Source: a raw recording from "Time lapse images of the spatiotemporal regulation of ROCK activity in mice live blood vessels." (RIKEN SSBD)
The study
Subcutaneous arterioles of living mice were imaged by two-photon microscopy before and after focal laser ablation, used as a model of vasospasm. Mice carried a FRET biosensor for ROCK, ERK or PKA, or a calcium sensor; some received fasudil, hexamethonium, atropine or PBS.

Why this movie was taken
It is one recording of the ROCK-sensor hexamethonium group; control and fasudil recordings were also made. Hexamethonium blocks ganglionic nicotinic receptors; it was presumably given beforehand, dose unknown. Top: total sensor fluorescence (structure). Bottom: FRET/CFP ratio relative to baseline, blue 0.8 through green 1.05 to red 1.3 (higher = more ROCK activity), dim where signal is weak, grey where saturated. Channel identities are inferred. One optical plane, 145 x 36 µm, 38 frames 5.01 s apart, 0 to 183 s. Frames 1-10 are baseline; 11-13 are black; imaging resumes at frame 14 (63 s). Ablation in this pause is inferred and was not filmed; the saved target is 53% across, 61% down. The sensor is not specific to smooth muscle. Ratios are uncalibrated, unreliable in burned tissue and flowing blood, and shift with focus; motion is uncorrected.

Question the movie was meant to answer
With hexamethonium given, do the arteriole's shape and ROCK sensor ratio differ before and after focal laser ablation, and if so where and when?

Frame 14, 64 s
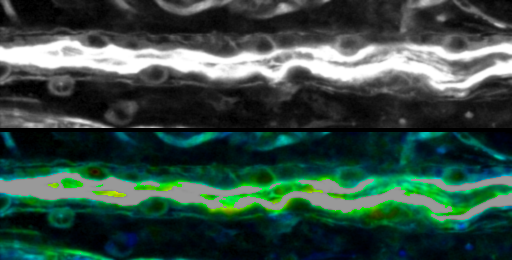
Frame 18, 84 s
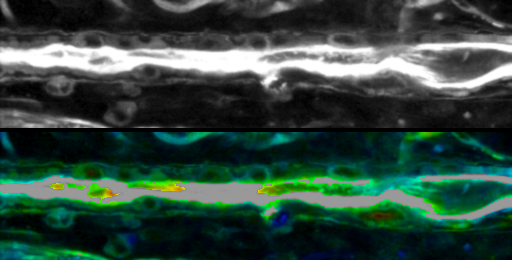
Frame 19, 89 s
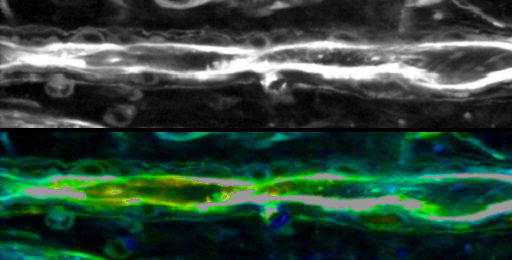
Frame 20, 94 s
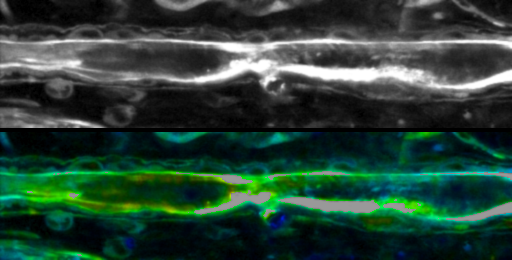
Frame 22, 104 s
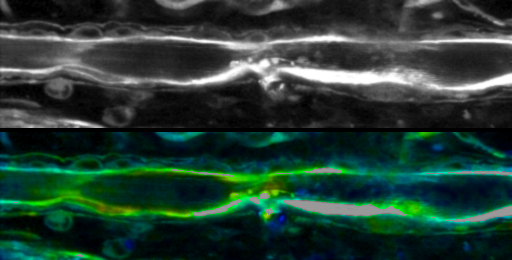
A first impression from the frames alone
Muscle profiles flatten and the lining straightens before the lumen reopens. Frames: at 64-74 s the closed stretch has a wavy lining pressed in by rounded muscle profiles. By 79-84 s the band is much straighter and the profiles flatter, yet the linings still touch. The bore opens only at 89 s. Established: bore depends on wall tension balanced against pressure, and narrow or collapsed vessels can need a threshold pressure to reopen. Inference: muscle tension may have fallen before the tube reopened, with closure then maintained by low pressure, cell contact or adhesion. If so, closure time overstates contraction time, which matters when bore is compared between drug groups. Longitudinal stretch or a small focus change could also straighten the lining.

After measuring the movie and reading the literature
Clamped arteriole straightens shortly before it reopens
In one mouse arteriole that clamped shut after laser injury, two closed stretches lost their waviness about 5 to 15 seconds before they opened, but the muscle profiles did not clearly flatten and the far end was already refilling, so it is untested whether the muscle had relaxed first.

The test that matters cannot be run: nothing in this movie reports muscle tension, calcium or blood pressure, and there is no z-stack. What can be judged is the order of shape changes, in one vessel.

When an arteriole clamps shut, shortened muscle throws its lining into folds. Here the folds did go before the bore opened, in 2 of 2 closed stretches measured. On the near side the lower edge of the bright band went from about 2.1 % excess length at 64-74 s to 1.3-1.4 % at 79-84 s; the upper edge went from 2.6-3.9 % to 1.3 % by 84 s, with 79 s overlapping the earlier range. A second method supports the upper edge but not the lower edge at 84 s. Beyond the lesion the lower edge fell from 12.2 to 1.4 % by 79 s, while most of that stretch opened at 84-89 s.

Flattened muscle was not confirmed. None of 3 near-side profiles loses height consistently; the one that shrinks does so in both directions, as a cell leaving the plane would.

The far end never fully closed, and its bore grew from 2.6 to 9.1 um between 69 and 84 s. The near stretch then opened beside the lesion first. I infer one process of relaxation and refilling, in which straightening is an early step. One measurement goes against pressure leading: beyond the lesion the waviness had begun to fall between 64 and 69 s, when the far bore was still narrowing. The first reader's account, tension falling while the tube stays shut, is therefore still open.

No other recording repeats it (0 of 5). In control 191220_2a the lower edge shows no late step. Its three muscle profiles disagree: one flattens only with opening, one earlier, one shrinks in both directions. Two further edge measurements were unusable or had nothing left to straighten.

Could the raw data produce it? No projection is involved, since this is one plane; the display is smoothed and clipped. Saturation merges the two linings, so only the band outline was measured, and a fading band could move a threshold edge; seven thresholds were used for that reason. A small focus shift or tilt at 74-79 s is possible, though near-side cells match well through 84 s. Near-side stretch is unlikely, with cell spacing steady at 163-167 px.

That tone and pressure together decide arteriolar closure is known (PMC12941644). What remains is an order of events in one vessel, its cause untested. The source paper was not found.

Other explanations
1. Tension fell first; low pressure, contact or adhesion kept the tube shut (first reader). For: 2 of 2 stretches straighten before local opening, and the stretch beyond the lesion starts before far refilling. Against: 0 of 3 near profiles consistently flatten; near outer cells do not move outward before frame 19. Control 191220_2a is mixed: profile b stays tall through closure and falls on opening (3.5, 3.5, 3.6, 3.6, 3.7, 3.6, 3.9, 3.9, then 3.5, 3.1, 2.6 um, frames 13-23), but a falls earlier (3.0 at 16 to 2.3 at 18) and c shrinks in both axes. Needs calcium and pressure: not run. 0.30.
2. Focus shift or tilt. For: background moves about 1 px at frames 16-17; the lower-left profile shrinks in both axes at 18. Against: near-side cell matches 0.96-0.99 to frame 18. Needs a z-stack: not available. 0.15.
3. Longitudinal stretch. Against: near-side cell spacing 165, 165, 167, 163 px at frames 14, 16, 17, 18. For, far half only: the distance from upL to upRR fell 361 to 354 px (frames 14-16), then rose to 359 by frame 18, about 1-2 %. 0.10.

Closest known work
Nearest opened: PMC12941644 (passages), a review stating that arterioles close when smooth muscle tension exceeds pressure and reopen when pressure exceeds the threshold, bed by bed. Same: closure and reopening depend on tone and pressure. Differs: no single-vessel shape. Left as new: only the order 'band straightens, then bore opens' in one vessel. PMC9481242 (opened, passages): optogenetic arteriole constriction with brief flow stop and recovery; no lining folds in the passages read. PMC7383902 (opened, keyword passages): biosensor review; no arteriole ablation passage found. PMC7487362 (not opened; opening lines): luminal wrinkling from the internal elastic lamina. PMC4188025 (not opened; opening lines): smooth muscle calcium in ear arterioles.

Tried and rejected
Control 191220_2a, x 70-155: lower edge 1.70, 1.05, 1.22, 1.13, 0.99, 0.92, 0.89 % in frames 13-19, no late step; upper edge rises to 2.16 at 16 then falls to 0.63 at 19 as the band begins to split, with wide threshold ranges, so not counted. Hexamethonium 200129_7f, x 370-450: lower edge already 0.11-0.17 % in frames 19-23; upper edge varies 0.2-5.6 with threshold, unusable. Hexamethonium 200115_8c: edges enclose neighbouring cells (lower 7-11 %), unusable. Gradient tracing failed in the other movies. Threshold outer diameter in the main movie jumped between layers, so outer widening could not be tested. Control 191229_3c and fasudil 191212_8b seen by eye only: closure partial or opening piecemeal. The ROCK ratio was not used because the band is saturated.

